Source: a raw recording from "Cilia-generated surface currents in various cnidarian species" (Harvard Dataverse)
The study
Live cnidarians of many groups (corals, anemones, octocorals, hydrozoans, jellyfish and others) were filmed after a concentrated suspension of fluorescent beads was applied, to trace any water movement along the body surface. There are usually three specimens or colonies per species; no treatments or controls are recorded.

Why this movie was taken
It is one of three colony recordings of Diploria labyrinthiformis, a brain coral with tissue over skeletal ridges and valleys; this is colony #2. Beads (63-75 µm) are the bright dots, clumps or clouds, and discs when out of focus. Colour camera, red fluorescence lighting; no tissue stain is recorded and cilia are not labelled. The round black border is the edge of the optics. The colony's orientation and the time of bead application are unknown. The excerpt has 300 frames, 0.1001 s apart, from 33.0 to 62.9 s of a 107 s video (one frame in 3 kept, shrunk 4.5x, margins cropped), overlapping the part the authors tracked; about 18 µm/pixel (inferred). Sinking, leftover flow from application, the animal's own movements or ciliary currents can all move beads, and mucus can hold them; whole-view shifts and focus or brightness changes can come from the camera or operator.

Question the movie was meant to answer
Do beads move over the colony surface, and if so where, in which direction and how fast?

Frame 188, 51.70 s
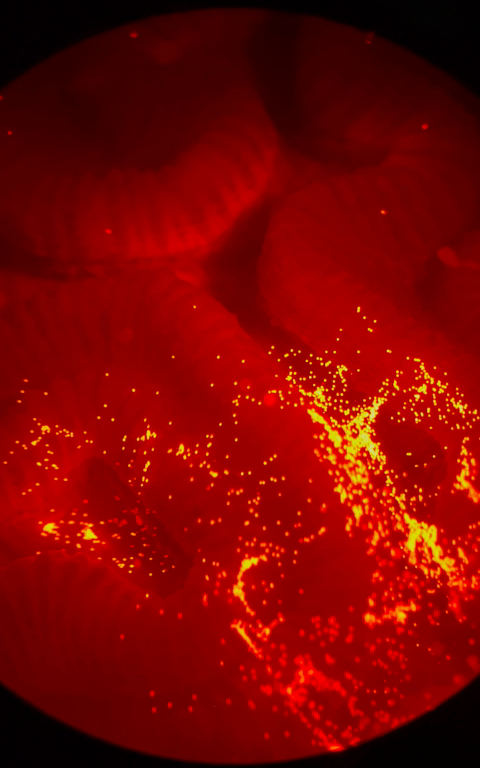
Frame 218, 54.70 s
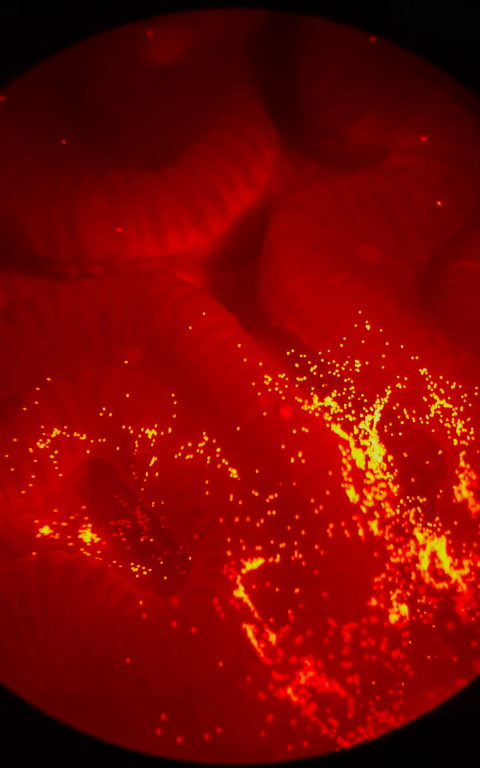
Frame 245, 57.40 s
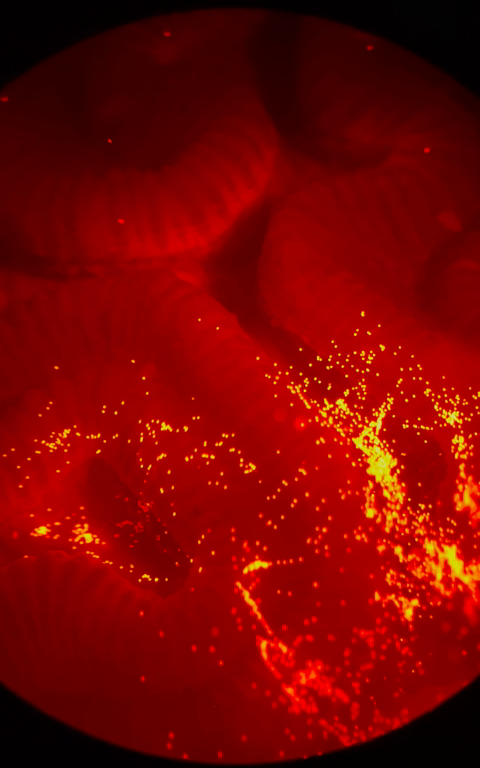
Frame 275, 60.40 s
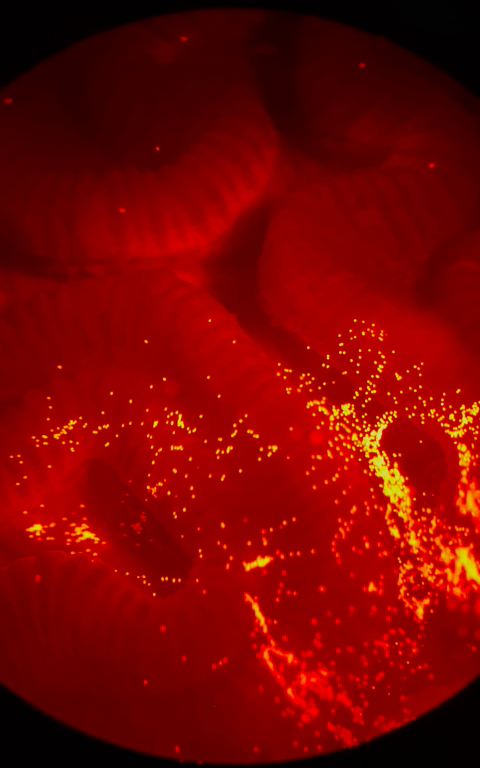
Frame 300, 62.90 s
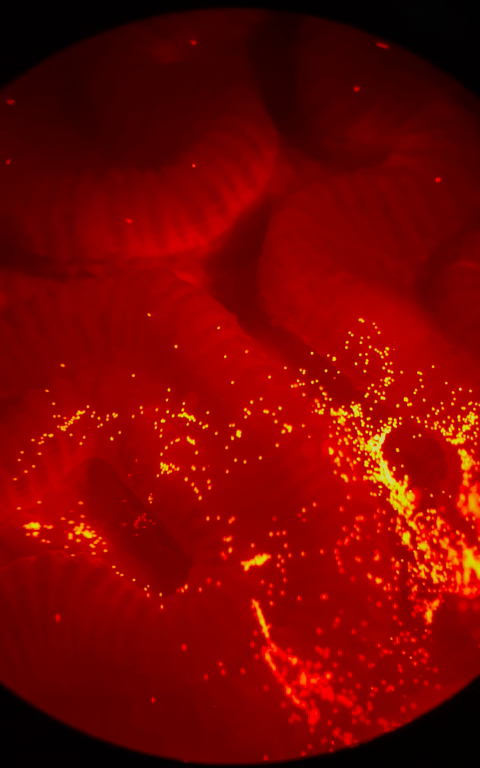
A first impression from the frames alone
A furrow clears itself of beads over its far wall. Seen: dim beads fan across the furrow floor at about 80 µm/s, pass the far wall and climb the adjoining flank at about 120-190 µm/s. Fewer than half of those held at 54 s remain at 62.9 s, and earlier tracking counted about five exits per entry. Established: beads sinking through still water should gather in hollows, and many corals clear sediment with cilia and mucus. Inference: something drives outward or upward transport, either outward ciliary beating or water rising from the furrow. If this is a valley with mouths, the flow would carry particles away from them; if it is a crest groove, it would be a clearance route. Leftover swirl could also flush the furrow, and beads sinking out of focus could mimic part of the loss.

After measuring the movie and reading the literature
Beads flow outward from one brain-coral furrow
In one small furrow of a living brain coral, tracked beads spread across the floor and left over the rim far more often than they came in (38 out, 5 in), so the furrow emptied; what drove them was not tested.

The tests that would settle the cause, arrested cilia, bare skeleton and a side view, do not exist for this recording. What can be settled is the motion.

A small dark furrow with a scalloped rim loses its beads. About 65 lay within its outline at the start, 43 at 54 s and 15 at the end. From frame 188 on, 38 tracked beads crossed the rim outward and 5 inward, mostly over the right wall. Starts, losses and crossings together account for the fall, so beads are not simply sinking out of sight. The outline shifted to nine other places gave nearly balanced traffic in eight. Tracks fan apart from the floor, and divergence is positive in all three periods when whole tracks are resampled. Beads move at about 70 um/s inside and 110-150 um/s on the flank. The first reader's numbers hold, with two trims: outflow was present from the start, and climbing is not demonstrated. Late outflow is also one-sided, with the left rim nearly still.

Leftover swirl is the serious rival. A few stray beads higher in the view drift rightward too, at 32-37 um/s. But the flank is faster and speeds up instead of decaying, and uniform drift does not diverge. A cilia-driven surface current remains the better account, at about 65%. I first argued that the larger neighbouring furrow collects beads; a crossing count went against this in two of three periods, so that argument is withdrawn. Dwindling supply also contributes, since most nearby patches lost beads.

Colony 1 has one furrow with similar net export (71:14, 45:15, 37:19), though weakening and with a clump left inside. Neither furrow of colony 3 exports consistently. So two of five furrows examined behave this way. Mouths are not resolved, so valley cannot be told from crest groove.

The premise that beads should gather in hollows is weakened by the source Methods: beads were made nearly neutral, sinking under 1 cm/min, and filming began after the water settled. That limit, 167 um/s, is still comparable with the speeds here. Projection onto a flat image may exaggerate the speed-up on the slope, but it does not make the crossing imbalance.

The source paper, PMC13111671, reports cilia-driven currents across corals, names Diploria among colonial corals with connected flows, and describes movement away from mouths in large-polyp corals. It credits earlier work with cleansing currents. The text read does not describe a Diploria furrow emptying, but its figures and predecessor were unavailable. This is a well measured case of a known kind.

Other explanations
1. Leftover swirl or tank flow, including an eddy in the pit (about 20%). FOR: late outflow mainly rightward; rightward stray beads at 32-37 um/s. AGAINST: the flank is about three times faster than those strays and accelerates; uniform drift has no divergence and would give near-equal entries and exits.
2. Water rising from the floor or polyp mouths rather than slip along ciliated walls (about 10%). It also gives divergence; only a side view separates it.
3. Beads lost by sinking or defocus, as main cause (under 5%). AGAINST: 28 tracks lost inside against 39 appearing, and the crossings balance the fall.
4. Exhausted upstream supply: a likely contributor to the emptying, since most shifted patches also lost beads; it does not explain 38:5 crossings.
5. Sliding mucus sheet. Clumps and strings are seen, but single beads fan apart; not excluded as a carrier.
6. Camera or tissue shift: at most 0.15 px.
DATA HANDLING: the movie is a 30 s excerpt, one frame in three, shrunk 4.5x, and a 2D projection of a 3D surface. Frame thinning is unlikely to mislead (beads move well under 1-2 px per frame). Shrinking can merge beads in clumps and break tracks, a serious limit in the larger furrow and colonies 1 and 3. Projection could turn vertical motion on sloping walls into apparent divergence or speed-up: the 67 to 151 um/s rise may partly reflect slope. It cannot by itself produce the rim-crossing imbalance. The excerpt hides bead application and later entry. The paper states 24 frames/s, the file 29.97; if the former is right, speeds scale down by about 20% and signs do not change.

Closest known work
Nearest opened: PMC13111671 (opened in part): the source study; cilia-driven currents, including away from mouths. What is left as new is only the measured export balance of one Diploria furrow (38 out, 5 in), repeated in one of two further colonies.
Its ref. 10 (Bouderlique, Petersen and coauthors; not found in the searches, not opened; known only as described in PMC13111671): meandering flow belts joining polyps in 14 corals, apparently including Diploria. It may already contain this.
Yonge 1928-29 and Lewis and Price (not opened; as described in PMC13111671): cleansing currents and species variation in flow towards or away from mouths, coenosarc or tentacles. The nearest known principle.
PMC7200650 (opened, passages): Porites lutea near-surface vortices vanish when cilia are arrested. It has the control missing here; scale and geometry differ.
PMC13319206 (opened, passages): black corals, ciliary flow to the mouth then out to tentacles, occasional ejection of particles. Different group and body form.
PMC5457406 (not opened; abstract only): sediment clearing in bleached corals.

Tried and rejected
Rejected on re-check: my first claim that the larger neighbouring furrow collects beads. Rim velocity was inward, but crossings favoured exit in 2 of 3 periods and divergence was about zero (0.008, 0.022, -0.018 per s). A first script failed on a missing module, rerun in a check. Rejected as main causes: camera drift, threshold-dependent loss of dim beads, polygon placement, sinking or defocus in the pit. Climbing from bead brightness and spot size: inconclusive. Valley or crest groove from background images: inconclusive. The stagnation point of the linear fit moves between periods and is not trusted. Furrow outlines were drawn by eye. One colony 3 furrow gave a positive late divergence (0.264, 0.126-0.352) from only 12 tracks, without net export. Searches for the earlier coral-flow paper and for Diploria ciliary currents did not return them.

